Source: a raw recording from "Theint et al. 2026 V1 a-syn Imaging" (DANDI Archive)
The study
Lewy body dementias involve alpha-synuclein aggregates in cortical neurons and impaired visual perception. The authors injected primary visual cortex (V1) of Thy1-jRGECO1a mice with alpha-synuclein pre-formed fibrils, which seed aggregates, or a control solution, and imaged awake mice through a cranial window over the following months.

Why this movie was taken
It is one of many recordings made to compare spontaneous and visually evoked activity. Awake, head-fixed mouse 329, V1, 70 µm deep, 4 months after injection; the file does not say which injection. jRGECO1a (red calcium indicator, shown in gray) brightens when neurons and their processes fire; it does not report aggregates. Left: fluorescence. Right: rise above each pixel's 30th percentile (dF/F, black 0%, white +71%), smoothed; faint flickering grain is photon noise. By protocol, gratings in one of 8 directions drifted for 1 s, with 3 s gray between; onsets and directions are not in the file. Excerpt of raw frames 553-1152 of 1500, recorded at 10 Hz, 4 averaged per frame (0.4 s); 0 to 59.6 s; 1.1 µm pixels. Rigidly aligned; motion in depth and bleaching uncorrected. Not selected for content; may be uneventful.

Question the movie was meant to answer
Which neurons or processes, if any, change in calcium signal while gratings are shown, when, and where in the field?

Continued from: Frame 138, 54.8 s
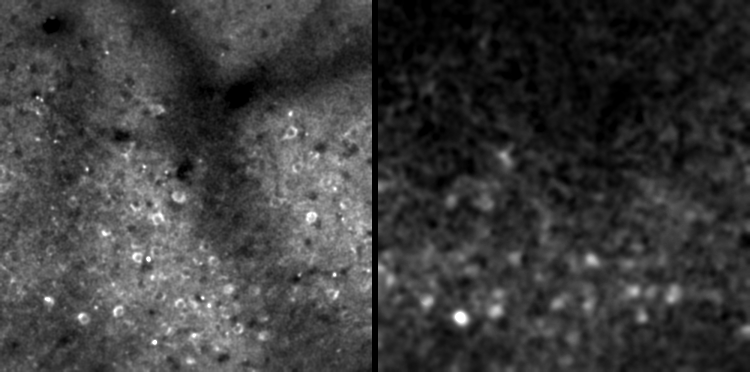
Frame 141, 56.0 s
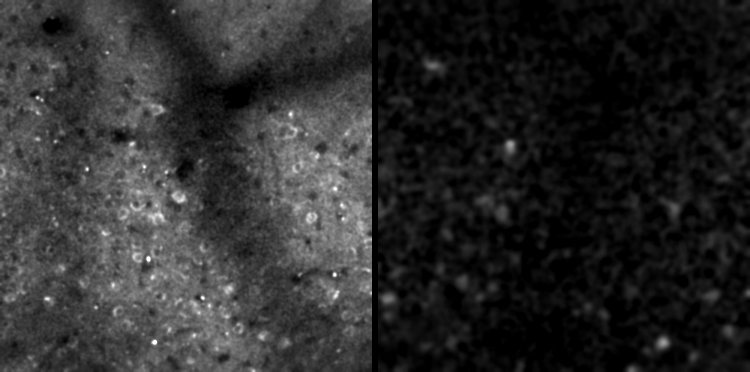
V1's group burst breaks up into brief firing that passes from cell to cell. By 55.2 s the lower-left soma that led at 54.8 s keeps only about a third of its rise and its ring has nearly vanished, an ordinary fall in 0.4 s for this indicator in a cell that is dim at rest. Meanwhile a ring-shaped soma left of the vessel shadow fills in beside a bright speck that does not change, which favours spiking; it is quiet again by 55.6 s.

At 55.6 s two lower-left neurons and two at the lower right take over, one of the latter roughly doubling its fluorescence. The lower-right pair stays raised, more weakly, at 56.0 s while the field falls, as expected for bursts with calcium still clearing. The branched process right of the shadow brightens at 55.2-55.6 s and fades at 56.0 s, while the ring-shaped soma beside it does not follow. It flashed in the same place at 6.0 and 7.2 s, so this is probably dendritic calcium of another neuron.

Left of the shadow, a faint branched profile at 54.8-55.2 s gives way to a compact spot at 56.0 s. The spot is the neuron that fired at 10.4, 14.0, 22.8 and 42.0 s; whether the branched profile belongs to it cannot be told. No grating response can be assigned.

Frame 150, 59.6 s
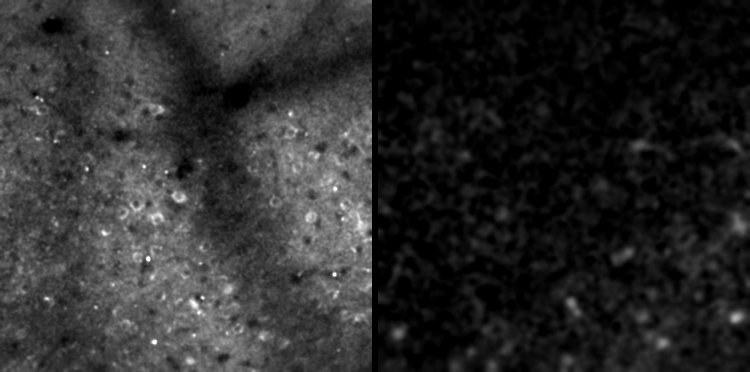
V1 ends the excerpt as it began, with a few neurons firing in turn. At 56.4 s the stronger of the 55.6 s lower-right pair rises again, so it fired two separate bursts. At 56.8 s one of the bright ring-shaped somata left of the vessel shadow fills in, with a thin process that may be dendritic, as a soma right of the shadow brightens. Both weaken at 57.2 s, consistent with brief bursts clearing.

A cell beneath the shadow rises at 57.2 s and stays raised at 57.6 s as the field falls to baseline, so the shadow does not hide all activity. Two adjacent lower-right somata lead at 58.4 s; one has been raised since 58.0 s and stays so through 59.6 s, suggesting sustained or repeated spiking. A lower-left soma fires at 59.2 s.

At 59.6 s the same lower-right soma that fired at 55.6 and 56.4 s rises once more, 4 s after its first burst, which fits the grating cycle without establishing visual drive.

Overall, sparse somata, mostly in the lower half, change one after another and none can be assigned to a grating. The diffuse signal is different: over the whole minute it tends to rise every 4 s, mostly 0.8-1.6 s after each multiple of 4 s, by about 5% above its average low point, so the neuropil probably follows the grating cycle.

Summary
Excitatory neurons in superficial V1 combine visual input, local recurrent excitation and arousal state. Their spikes let in calcium, which jRGECO1a reports as a brightening with a half-decay of only 0.11-0.18 s in these mice [PMC6181368]. In this minute, firing was sparse and constantly changed hands. Scattered groups brightened together at 0.8, 10.8, 24.0, 38.8, 42.0 and 54.8 s, often with a diffuse neuropil rise of up to about 20% that probably includes shared synaptic input. Between groups, single neurons took turns (4.8-6.0, 17.2-21.2, 25.6-26.4, 40.4-41.2, 53.6 s), and near-silence followed at about 15.6, 34.8 and 51.2 s. The most convincing bursts were somata that filled in and dimmed within one to three seconds while their surroundings stayed low. Some appeared to include dendrites, as in the triangular neuron at 0.0 and 36.4 s. Vessels, nuclei and bright specks kept their pattern through the abrupt field-wide rises and falls (6.0, 14.4, 24.4, 26.8 s), so these were mostly changes in tissue calcium, not measurable shifts in depth or illumination, though small shifts cannot be excluded.

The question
Partly. The neuropil probably followed the gratings: its diffuse signal repeated with the 4 s cycle in both halves of the excerpt, peaking mostly 0.8-1.6 s after each multiple of 4 s, about 5% above its average low point. Three other grating recordings in the dataset showed the same 4 s rhythm, and a spontaneous recording from this mouse did not. In other work, V1 neuropil also responds to gratings more reliably than neighbouring somata [PMC5519560]. Somatic bursts as a whole did not keep to the cycle, and none can be assigned to a direction. Most active cells lay below the vessel fork, on both sides of its shadow and some beneath it; good examples are at 5.6-6.0 s (right of the shadow), 20.0 and 20.8 s (left), 24.0-24.4 s (a group), 36.0 s (lower edge) and 53.6 s (right). Repeats near 4 s in single cells (10.4, 14.0, 18.0 and 22.4 s; 42.0, 45.6 and 49.2 s; 55.6 and 59.6 s) are suggestive, but extra and missing events and unknown onsets prevent assignment. Fibril effects cannot be judged from one recording of unstated treatment.

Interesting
1. Neuropil kept the 4 s cycle while somatic bursts did not. Incoming axons and dendrites may respond to every grating, while each soma fires only for some directions; stimulus-linked arousal or movement could also contribute. Confidence in the rhythm is moderate, in the cause low to moderate. Test: align to recorded grating onsets and directions, with running and pupil size.

2. Some cells recurred together: a lower-left and a lower-right soma at 24.0 and 42.0 s, and a lower-edge soma with one left of the shadow at 10.4, 14.0 and 22.4-22.8 s. Shared tuning, recurrent connections or chance could explain this. Confidence is low with so few repeats. Test: longer recordings with stimulus labels, then single-cell optogenetic activation.

3. Bright ring-shaped somata kept dark nuclei between bursts and still produced clear transients (49.6, 53.6 s), so high baseline fluorescence probably does not mean lost function. It may reflect strong expression or raised resting calcium. Confidence is moderate. Test: measure resting calcium by lifetime imaging with a suitable sensor, then stain the same cells for phosphorylated alpha-synuclein.

